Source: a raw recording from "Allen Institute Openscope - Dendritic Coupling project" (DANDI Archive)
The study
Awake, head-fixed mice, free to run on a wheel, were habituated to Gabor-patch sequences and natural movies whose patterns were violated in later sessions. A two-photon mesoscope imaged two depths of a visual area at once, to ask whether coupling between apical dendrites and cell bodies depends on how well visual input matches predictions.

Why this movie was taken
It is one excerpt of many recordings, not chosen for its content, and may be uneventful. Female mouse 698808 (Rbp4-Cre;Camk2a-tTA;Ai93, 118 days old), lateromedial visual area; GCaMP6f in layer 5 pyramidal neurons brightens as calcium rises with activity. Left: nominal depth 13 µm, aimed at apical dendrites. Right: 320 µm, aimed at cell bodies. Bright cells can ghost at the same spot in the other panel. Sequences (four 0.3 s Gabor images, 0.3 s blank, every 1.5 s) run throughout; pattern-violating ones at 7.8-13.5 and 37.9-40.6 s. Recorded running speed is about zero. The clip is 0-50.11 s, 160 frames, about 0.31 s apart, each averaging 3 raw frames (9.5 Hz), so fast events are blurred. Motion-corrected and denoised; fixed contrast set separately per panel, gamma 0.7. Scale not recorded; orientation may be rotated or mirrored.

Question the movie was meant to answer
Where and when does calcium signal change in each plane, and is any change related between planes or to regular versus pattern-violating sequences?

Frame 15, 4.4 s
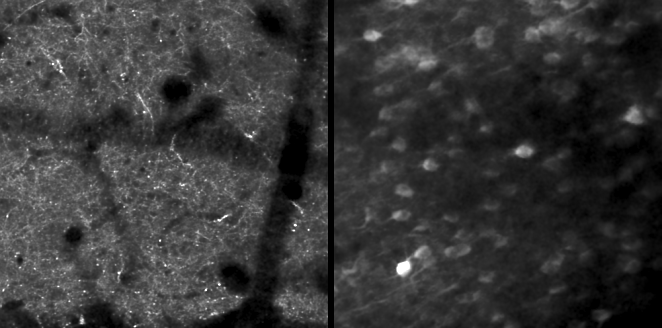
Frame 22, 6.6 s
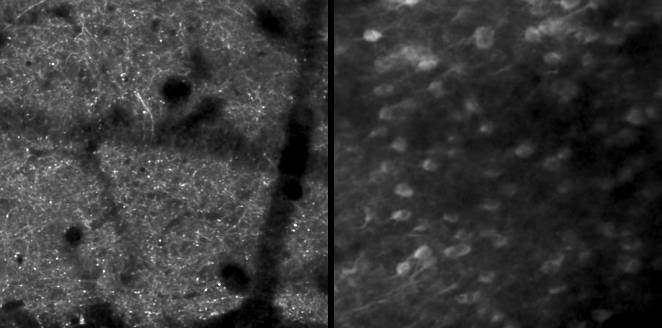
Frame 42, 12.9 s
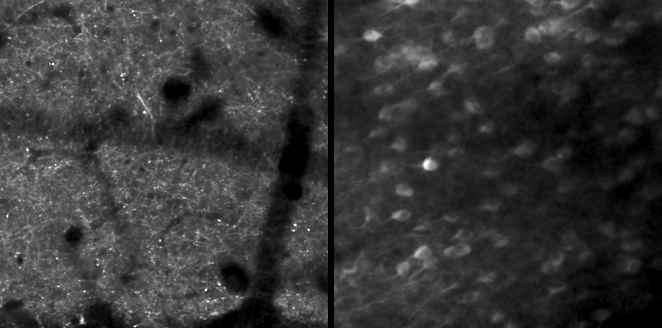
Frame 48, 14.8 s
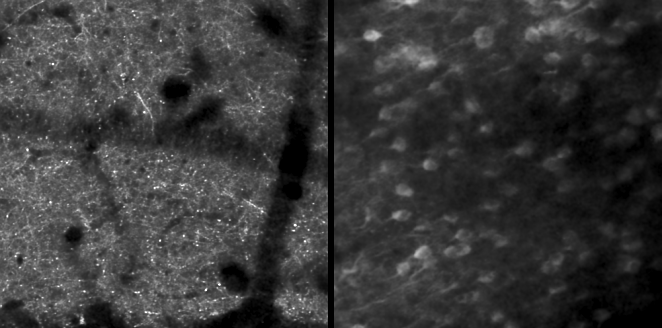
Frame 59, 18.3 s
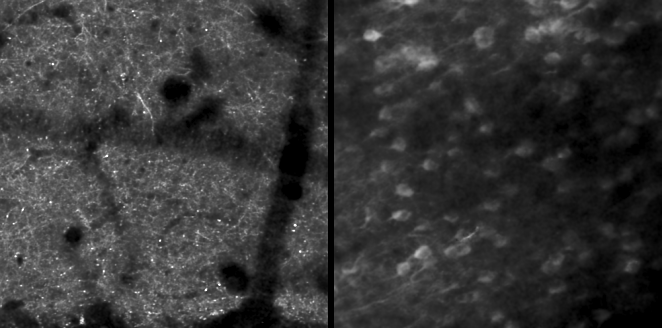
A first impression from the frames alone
A sparse dendritic set fires in both planes at one phase of the 1.5 s image sequence, with no matching soma in view. Seen: the same superficial segments and one short deep process light in the same frames fourteen times (0.6, 5.4, 8.2, 14.2, 15.8, 17.3, 21.7, 23.3, 24.9, 26.5, 29.3, 36.9, 38.1, 48.8 s), all in a narrow part of the cycle. Somatic onsets as a whole are not locked, and the soma beside the deep process barely changes. Inference: this is probably one visually driven neuron whose tuft branches and a deeper dendrite cross both planes while its soma lies elsewhere. It fires on fewer than half of the cycles, so the drive is precisely timed but unreliable. A branching, beaded axon is the main alternative.

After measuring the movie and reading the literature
Linked branches at two depths follow image sequence
In a mouse watching a repeating picture sequence, a few fine branches at the brain surface and a short branch about 300 µm deeper lit up together, soon after the sequence began, on 15 of 33 repeats (not every branch each time), and they lit together again three days later, as expected if they belong to one nerve cell whose body is out of view.

Three limits come first. No branch was traced to a soma. The phase lock rests on one 50 s clip, and the only joint event in a second session fell at another phase. The cause of the timing is untested.

Within those limits the observation holds. A map of brightness at the listed moments isolates seven superficial pieces and one short, thick process in the deep plane. Each piece correlates with the deep process at 0.71-0.92, with no lag resolvable at 0.3 s. Two cells that merely shared a stimulus phase would still match if one trace were moved by whole 1.5 s cycles. That shift drops the match to 0.38 or less in 33 of 33 shifts for 7 of 7 pieces. Three days later, in the same field, all seven pieces and the deep process rose together again at one double event. One cell is therefore the best account, about 0.78 as dendrites and 0.12 as an axon. No soma in view fits: nothing distant in the deep plane exceeds 0.57, and the neighbouring soma fires separately at 44.75 s.

Activity falls on 15 of 33 cycles, peaking 0.24-0.62 s after the inferred onset. Automatic detection agrees, with none of 5,000 jittered surrogates as strong. A scan of every pixel finds the strongest 1.5 s rhythm in this set, and no comparable rhythm at six other periods. The first image is the likeliest drive, which is an inference. Skipped cycles need not mean unreliable drive, since the related published design changes mean orientation at random and redraws patch positions between days. That could also move the phase between sessions, but neither point is recorded here.

Several measurements pull the other way. Pieces do not fire equally: each shares only 7-11 of the deep process's 12 threshold hits, and three pieces hardly share its amplitude (0.12-0.29). At 5.4 s the forked piece is brightest while the long one barely changes. High correlation alone is also cheap here, because somata with only two or three events match unrelated superficial pixels at up to 0.98.

Data handling is an unlikely source. Averaging three frames blurs timing and could hide lags below 0.3 s, but cannot link chosen places in two planes. Denoising was applied in this clip and not in the repeat. Ghosting fails the position test and is detected where it exists. Each plane is a thin section, so small focus shifts could mimic branch differences. The excerpt is short, so phase strength may not represent the session.

The nearest opened paper, PMC6974354, already shows synchronous tuft signals coupled to the soma in traced V1 cells. What remains new is one LM example, re-identified after three days and locked to a Gabor sequence.

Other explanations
1. One cell's branching axon crossing both planes (about 0.12). For: beaded spots, thin segments. Against: the deep process looks thick with a forked halo (inference). Not excludable without tracing.
2. Two or more similarly tuned cells (about 0.07). For: amplitudes vary between pieces; in shared cycles the amplitude correlation with the deep process is only 0.12-0.29 for three pieces, against 0.55-0.73 for four; the weakest piece, near (92,99), may include another cell (24.9 s event). High correlation alone is weak evidence: deep somata with 2-3 events match unrelated superficial pixels at up to 0.98. Against: the deep process has 12 hit cycles, whole-cycle shifts fail, and the set re-forms 3 days later.
3. Crosstalk (under 0.02): positions do not match between panels.
4. Motion, denoising or display (under 0.02): other structures do not lock; the repeat is not denoised.
5. Chance phase (under 0.01 in this clip): jitter test 0 of 5,000, and the whole-movie period scan.

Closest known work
Nearest: PMC6974354 (passages opened), Francioni et al.: sibling tuft branches of traced V1 L5 neurons correlate at r=0.92, about 3% of transients are branch-specific, soma-tuft coupling is high. Same: synchronous signals across a tuft and along the cell. Differs: traced, sparse cells, gratings or darkness, V1. Left as new: one untraced example in LM, in dense labelling, recognisable again after 3 days, locked to a 1.5 s Gabor sequence.
PMC10192216 (passages opened): A-B-C-D-G design; patch positions fixed within a session and redrawn between days; four mean orientations; ROIs aligned to sequences. Each mouse is listed with one imaging plane, so no paired planes.
PMC10860604 (passages opened): pattern-violation responses of somata and apical dendrites over days; no paired same-cell signal in the passages read.
PMC7001879 (abstract only, not opened): tuft-wide reward-related events in barrel cortex.

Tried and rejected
Crosstalk. In-view soma as owner: no distant pixel above 0.57; the other phase-locked deep ROI, soma (433,85), has r=0.06 with the set. General phase locking: p<0.01 in 10 of 101 left and 2 of 16 right ROIs, most of the left ones members of this set; no pixel outside the set exceeds the scan's 0.3 mark, but none inside does either. Common tuning alone: whole-cycle shifts. Phase lock 3 days later: not seen, one double event. The automatic ROI search in a check found no usable ROI in rec_15985837, so it is uninformative there. A systematic soma-to-tuft tilt could not be measured: too few events per soma. First registration attempt failed on software. Not run: z-stack tracing, full-session phase histogram at 9.5 Hz, orientation per cycle (data not provided).

